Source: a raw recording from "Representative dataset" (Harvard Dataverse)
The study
The authors use single-molecule FRET on the full-length adhesion GPCR ADGRL3 (latrophilin-3) to follow the distance between its extracellular GAIN domain and its transmembrane domain. Receptors made in HEK293T cells carry Cy3 and Cy5 at two unnatural amino acids, are extracted in detergent and are captured on PEG-coated glass by an anti-GFP antibody.

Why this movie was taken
It is one of four fields, wild type or cancer-associated GAIN mutant S810L/E811Q, each with or without the activating synthetic antibody fragment LK1. This is mutant plus LK1 (1 µM, presumably present throughout). There are no cells; an isolated spot is usually one receptor, and not all carry both dyes. Green is Cy3 donor, magenta Cy5 acceptor, white both. Inferred illumination: donor laser 0-45.8 s (more magenta relative to green means higher FRET); dark 45.8-46.9 s; direct acceptor excitation from 46.9 s (magenta marks only unbleached Cy5, not FRET). TIRF; 205 frames, each a mean of 12 raw frames, 0.36 s apart (assuming 30 ms exposures), so faster changes are averaged out. Overlaid camera halves, smoothed, background-subtracted, central crop enlarged 2x; scale unknown. Contrast is set per movie; bleed-through and bleaching are uncorrected.

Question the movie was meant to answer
What FRET levels do individual mutant receptors show with LK1, do they change over time, and which spots carry an active acceptor?

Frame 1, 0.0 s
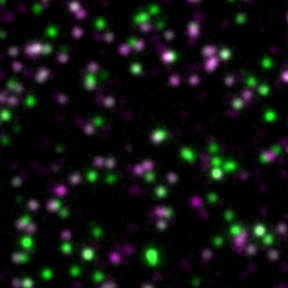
Each isolated spot is probably one full-length ADGRL3 receptor, taken out of the membrane in detergent and tethered to glass. Outside the membrane, the GAIN domain holds a buried peptide, the tethered agonist. In adhesion GPCRs this peptide can activate the seven-helix transmembrane domain, either when the extracellular fragment comes off or, as some work suggests, when it becomes exposed in the intact receptor. How the GAIN domain sits over the transmembrane domain may therefore tune signalling. The S810L/E811Q substitutions and LK1 binding could each shift that arrangement, and energy transfer from Cy3 to Cy5 reports it as a distance.

Under donor excitation, the mutant receptors with LK1 already form a mixed population. Many emit mainly through Cy5, consistent with the two domains being close together; others share emission between both dyes, suggesting intermediate separations or exchange faster than the 0.36 s average. Many more show almost only Cy3. These may hold the GAIN domain far away, or may simply lack a working Cy5, which only the later direct acceptor excitation can help separate. The largest, brightest spots and touching clusters probably contain several receptors. One frame cannot show whether any receptor switches between arrangements.

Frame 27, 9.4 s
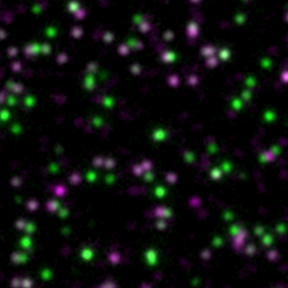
Over these nine seconds individual mutant receptors change one by one while many neighbours hold their FRET level, so this is single-molecule switching and dye loss rather than a collective response. Most visible changes run toward Cy3: receptors with shared or Cy5-rich emission become Cy3-dominant, several with a brighter donor, confirming that transfer was draining Cy3. Such jumps could mean the GAIN domain moved away from the transmembrane domain, but irreversible Cy5 bleaching looks the same, and it probably explains many of them.

Two receptors are more informative. One goes from Cy5-rich to shared emission, stays there for a few seconds, then becomes Cy3-dominant; that plateau suggests an intermediate separation, although dye behaviour could produce it. Another appears to go the opposite way, from Cy3- to Cy5-dominant within about 3 s, before disappearing. Bleaching cannot cause that; domain approach or Cy5 leaving a dark state could. Spots that vanish outright have probably lost Cy3, or detached.

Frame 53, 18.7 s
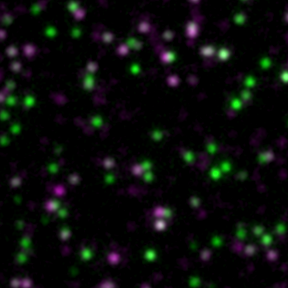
The mutant receptors with LK1 keep changing one by one, and some now show changes that Cy5 bleaching cannot explain. One isolated receptor emits almost entirely through Cy5 until 15.5 s, then shares emission between both dyes by 17.3 s and stays there. Its Cy5 is still fluorescing, so its GAIN domain probably moved partway from the transmembrane domain, although altered dye photophysics could look similar. A second receptor, overlapping a Cy3-only neighbour, shifts similarly.

In one bright, elongated spot, shared emission turns Cy3-dominant by 14.0 s, then regains Cy5 by 18.7 s. This fits either GAIN movement out and back or Cy5 blinking, and the spot may hold two receptors. Another receptor gains brightness in both dyes, which energy transfer alone cannot produce; a second receptor or a recovered dye probably contributes.

Others lose Cy5 emission for good within the interval, as bleaching predicts, and several vanish. Many neighbours hold steady, so any exchange in them is either slow or faster than the averaging.

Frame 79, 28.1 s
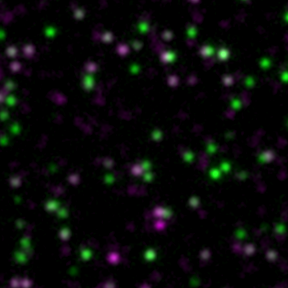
Several mutant receptors now shift toward higher energy transfer, and the clearest shift reverses, so exchange with LK1 bound may run both ways. An isolated Cy5-rich receptor loses most of its remaining Cy3 signal at about 20.3 s while its Cy5 brightens by nearly half, then returns to its earlier levels at 24.8 s. Opposite changes in the two dyes suggest that the GAIN domain moved closer to the transmembrane domain for about 4 s, but Cy5 gains more than Cy3 loses, so dye photophysics probably contributes. The elongated spot that regained Cy5 at 18.7 s loses it again at 21.6 s, with Cy3 rising in exchange, back to the level it held before. Two levels revisited fit either a GAIN movement or one blinking Cy5. A few other receptors drift modestly toward Cy5.

A bright shared-emission spot also becomes Cy5-dominant by 20.5 s, but without any Cy5 gain, so a second, Cy3-only receptor in it probably bleached. Elsewhere, a Cy5-rich receptor becomes Cy3-dominant at 19.2 s and stays so, through either Cy5 bleaching or GAIN movement away. Another elongated spot first loses much of its Cy3, then turns Cy3-dominant by 26.6 s, probably combining separate losses from two receptors.

Several Cy3-only receptors vanish, as expected for bleaching. One shared-emission receptor lights up at about 20 s exactly where a receptor with the same two dye levels shone during the first two seconds, so its Cy3 probably recovered from a long dark state.

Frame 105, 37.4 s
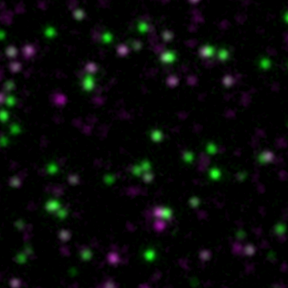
The mutant receptors still switch individually, and one now shows a brief move to high energy transfer. This isolated receptor shares emission between both dyes through 29.9 s, becomes brightly Cy5-dominant at 30.2 s, with Cy5 gaining about what Cy3 loses, and is gone by 32.0 s. Cy5 bleaching cannot produce that first step; the GAIN domain probably closed toward the transmembrane domain, although Cy5 photophysics could mimic it. Losing Cy3 then would silence both dyes.

Changes the other way are abrupt and lasting. One shared-emission receptor turns Cy3-dominant by 32.0 s, and a Cy5-rich one, the left member of a tight cluster of three near mid-field, at 34.6 s, through Cy5 bleaching or domain separation.

Other changes belong to the dyes. From 33 s the lowest receptor of that same cluster jumps between two Cy3 levels about twofold apart while its weak Cy5 signal does not fall in exchange, so its Cy3, not its GAIN domain, is probably switching. An elongated Cy3 spot, probably two receptors, halves at 28.4 s and recovers by about 33.5 s, and a receptor that had faded to a faint residue returns brightly at 33.8 s. Dye blinking fits both, though new capture could explain the second. One Cy5-only signal brightens slowly with almost no Cy3 to lose, so energy transfer alone does not explain it. Several other Cy3-only receptors stay dark, thinning the readable population.

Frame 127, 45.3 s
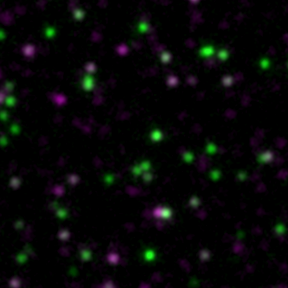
At the end of donor excitation the most restless receptor is probably flickering in its Cy3, not moving its GAIN domain. In the cluster of three near mid-field, the lowest receptor is brightly Cy3-dominant at 38.9 s, dim with both dyes visible at 40.0 s, brighter in Cy3 again at 41.4 s and dim by 42.5 s. Energy transfer would make its two dyes change in opposite directions, as they do in its neighbours, but here Cy3 changes two- to threefold while the weak Cy5 signal stays flat or rises slightly with it. Blinking of one of two Cy3 dyes, or a dimmed Cy3, fits better than domain movement or Cy5 blinking; the shared look of the dim state comes from Cy3 falling, not from Cy5 rising.

Another, isolated receptor goes from shared to Cy5-dominant emission by 41.0 s and stays there. Its Cy5 does not brighten as its Cy3 disappears, so domain approach is unlikely; an overlapping receptor probably lost its Cy3. A Cy5-rich receptor at the foot of another cluster loses most of its Cy5 emission at about 39 s with only a small Cy3 gain.

Two shared-emission receptors become Cy3-dominant, at 38.9 and 42.3 s, then go dark, an order that fits Cy5 bleaching followed by Cy3 bleaching. The elongated spot that switched back and forth earlier loses its remaining Cy5 by 45.0 s, with Cy3 rising, too late to tell whether this lasts. Most others hold their FRET level, or lose Cy3.

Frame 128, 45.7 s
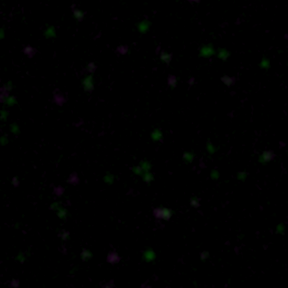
The receptors have lost their excitation rather than changed state. Nearly every Cy3 and Cy5 signal drops together to roughly a tenth of its level 0.36 s earlier, and independent molecules could not bleach, detach or move their GAIN domains in such unison. The donor laser most likely shut off partway through this average, leaving perhaps one lit 30 ms exposure.

In that brief sample, most receptors keep their FRET class: Cy3-dominant ones remain so, Cy5-rich ones remain Cy5-rich, and several with shared emission still show both dyes. This slightly favours an intermediate separation, or exchange faster than about 30 ms, over slower switching blurred by the usual averaging, though few photons support it. The receptor whose Cy3 flickered in the mid-field cluster now looks Cy3-dominant, and another shared-emission receptor looks more Cy5-rich, but neither can be called a domain movement. Which Cy3-dominant receptors retain a working Cy5 remains open.

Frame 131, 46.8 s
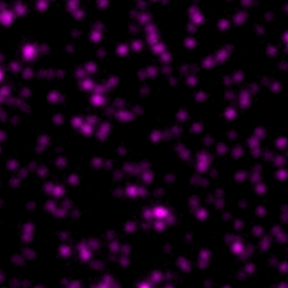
Direct excitation now reveals which mutant receptors still carry a working Cy5. Far more receptors light up than were readable before, and most sit where no Cy3 signal remained, so they probably never carried Cy3 or had lost it to bleaching. Cy3 is silent because this laser does not excite it; this signal says nothing about distance.

Nearly all receptors that were Cy5-rich or shared emission at 45.7 s reappear, confirming that their Cy5 was active. The Cy3-dominant group splits. Several, including the bright one low in the field, show no Cy5 and so lack a working acceptor. Others coincide closely with a Cy5. The upper member of the mid-field cluster of three is the cleanest: it switched from Cy5-rich to Cy3-dominant in one step at 14.0 s, yet a Cy5 of ordinary brightness still sits there, and a receptor at the left edge that switched at 4.0 s is similar. Their GAIN domains may sit far from the transmembrane domain. However, almost no transfer was left after the switch, which a Cy5 resting in a dark state and now recovered, or a second receptor with only Cy5, would also give. The isolated bright spot near mid-field also keeps Cy5, but it probably holds several dyes and says less. The receptor whose Cy3 flickered retains Cy5 too, consistent with a change in Cy3 alone.

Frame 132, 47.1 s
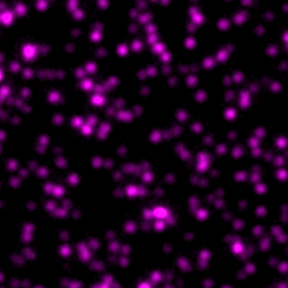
The mutant receptors have probably not changed state. Nearly all the same Cy5 dyes brighten together, about 1.8-fold, and hundreds of independent receptors could not recover their dyes in such unison. The direct-excitation laser most likely switched on partway through the previous average, and this is the first fully lit one.

The map of active acceptors is therefore almost unchanged but easier to read: faint Cy5 signals stand out better, and few if any clearly new ones appear. That makes it less likely that the Cy3-dominant receptors lacking Cy5 at 46.8 s were missed only because of the short exposure, although a Cy5 in a long dark state would still escape detection.

The gain is shared across the field, including the crowded chain near the top; the few signals that seem to gain less are mostly the brightest, which have reached the limit of the display, so no Cy5 loss can be read from them. Cy3 remains unexcited, so nothing here reports where the GAIN domain sits.

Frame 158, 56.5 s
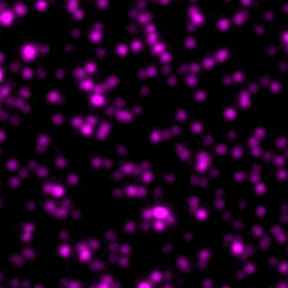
The mutant receptors' Cy5 dyes now age one at a time. Most stay lit through more than nine seconds of direct excitation, so the acceptor map holds. The losses are scattered and lasting, as expected for bleaching: one of the closely spaced dyes in the faint row at the upper left is gone by 53.3 s, and a faint member beside a bright pair at the upper right is also lost.

Other signals drop only partway and stay lower, including an isolated bright one by 53.3 s. Two Cy5 dyes within one spot would explain this: either two receptors, or one receptor carrying Cy5 at both sites if labelling was random. Such double-Cy5 receptors could also account for some of the signals that lacked Cy3.

Cy5 is not perfectly steady: one dye beside the bright upper-left cluster dims at 48.6 s and recovers by 50.4 s, while another signal ends brighter. With no FRET here, these are probably photophysical changes. They keep Cy5 blinking a real alternative to GAIN movement for the earlier reversible switches.

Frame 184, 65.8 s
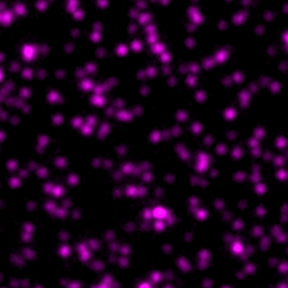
The mutant receptors' Cy5 dyes are still being lost slowly and independently, with partial drops outnumbering complete disappearances. An isolated bright spot in the upper right gives the clearest case: it falls in two separate steps, at about 62.5 and 64 s, to roughly a quarter of its brightness, as expected when Cy5 dyes in one spot bleach in turn. The brighter member of a well-separated pair falls by 57.9 s to about its partner's level and stays there. Such steps strengthen the idea that some spots carry two or more Cy5 dyes, although a lasting shift to a dimmer Cy5 state could look similar. One faint signal above another in the lower right is gone by 65.8 s, probably through bleaching of a single dye.

Other drops reverse. The brightest spot in a compact cluster of three dims to less than half by 61-63 s and regains much of its brightness by 65.8 s, and one receptor of the upper-right pair drops by half at about 57 s and recovers by 62 s, so these were Cy5 dark states and not bleaching. A few Cy5 signals end brighter, including one just below a faint member of the lower-left group. With only Cy5 excited, none of this can be GAIN movement; it is probably a change in the dye's photophysics or surroundings. Acceptor brightness alone is therefore weak evidence for domain approach in the earlier FRET phase. Most of the active acceptors persist.

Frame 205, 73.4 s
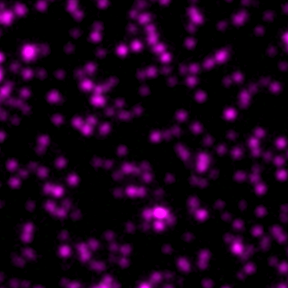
The mutant receptors' Cy5 dyes keep failing one at a time, and one now blinks on and off. In the elongated spot beside the cluster of three left of mid-field, the lower emitter is largely dark by 66.9 s, relit by 69.8 s and dark again at 73.4 s, while its neighbour stays lit. Direct excitation reports no distance, so this is probably Cy5 entering and leaving a dark state. Such seconds-long blinking makes the earlier reversible drops toward Cy3 weaker evidence for GAIN movement.

A broad bright spot just right of that cluster dims from about 69.8 s and is faint by 73.4 s, as expected if several Cy5 dyes bleach in turn. A member of the upper chain drops partway by 70.9 s and stays lower, while one receptor at the left edge fluctuates brighter.

Most active acceptors survive to the end, so Cy5 bleaches slowly under this laser; donor-phase losses occurred under different illumination.

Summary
In ADGRL3 the GAIN domain holds a tethered agonist near the transmembrane domain, so the separation of the two may tune activation; FRET follows it in single S810L/E811Q receptors with LK1. At 0 s the receptors already form a mixed population: of about 110 readable spots, roughly 45 are Cy3-dominant (far apart, or lacking a working Cy5), 40 share emission (intermediate or rapidly exchanging) and 25 are Cy5-rich (domains probably close). Until 45.3 s they change individually while many neighbours hold steady. Most changes run toward Cy3, and bleaching probably explains many. A few run toward Cy5, at about 3.3, 18.7, 20.3 and 30.2 s. One elongated spot switches down, back and down again at 13.0, 18.7 and 21.6 s, and one isolated receptor visits a more Cy5-rich state from 20.3 to 24.8 s. The restless receptor at 33-42.5 s changes mainly in Cy3 brightness, so it is probably dye flicker. Cy3 losses steadily thin the readable population to about half. At 45.7 s excitation fails for all receptors together, which is the laser, not a receptor response. From 46.8 s direct excitation maps working Cy5, most of it where no Cy3 was readable. Most acceptors last to 73.4 s, with scattered losses, partial drops and blinking.

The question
The movie answers this partly. The 0.0-45.3 s frames show Cy5-rich, shared and Cy3-dominant receptors, but without a distance scale these are classes, not calibrated FRET values. Some do change over time, in both directions; many do not. Bleaching, blinking and overlapping receptors prevent most changes from being assigned to GAIN movement. The acceptor part is answered best: 46.8 and 47.1 s show which spots carry active Cy5, including nearly all that were Cy5-rich or shared at 45.7 s and only some that were Cy3-dominant. The effect of the mutation or LK1 cannot be judged from one field. In the sister fields, spots emitting mostly through Cy5 at the start were about a third of the mutant without LK1, against a quarter here and about a tenth or less of both wild-type fields. This hints that the mutation favours closer domains, but labelling may differ and each condition is one field.

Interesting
1. About a quarter of the receptors that turned lastingly Cy3-dominant still had a Cy5 at the same place, far more than chance overlap predicts. The upper member of the mid-field cluster of three (switch at 14.0 s) and a left-edge receptor (4.0 s) are clean examples. GAIN may have opened widely in them, but almost no transfer remained, so a Cy5 dark state that later recovered, or a co-located Cy5-only receptor, is as likely. Confidence is low to moderate. Alternating excitation would test it.

2. Many receptors held one level for tens of seconds, and shared emission survived even the brief 45.7 s exposure. This could mean slowly exchanging subpopulations, for example with and without LK1, or a stable intermediate. Confidence is low to moderate. LK1 titration and faster recordings would help.

3. About two thirds of the Cy5 signals sit where no emission was readable even at 0 s. Incomplete or double-Cy5 labelling is likely, and stepwise Cy5 losses show that some spots hold several; loss of a GAIN fragment carrying Cy3 is a speculative alternative. Counting bleaching steps and using a cleavage-deficient receptor would separate them.

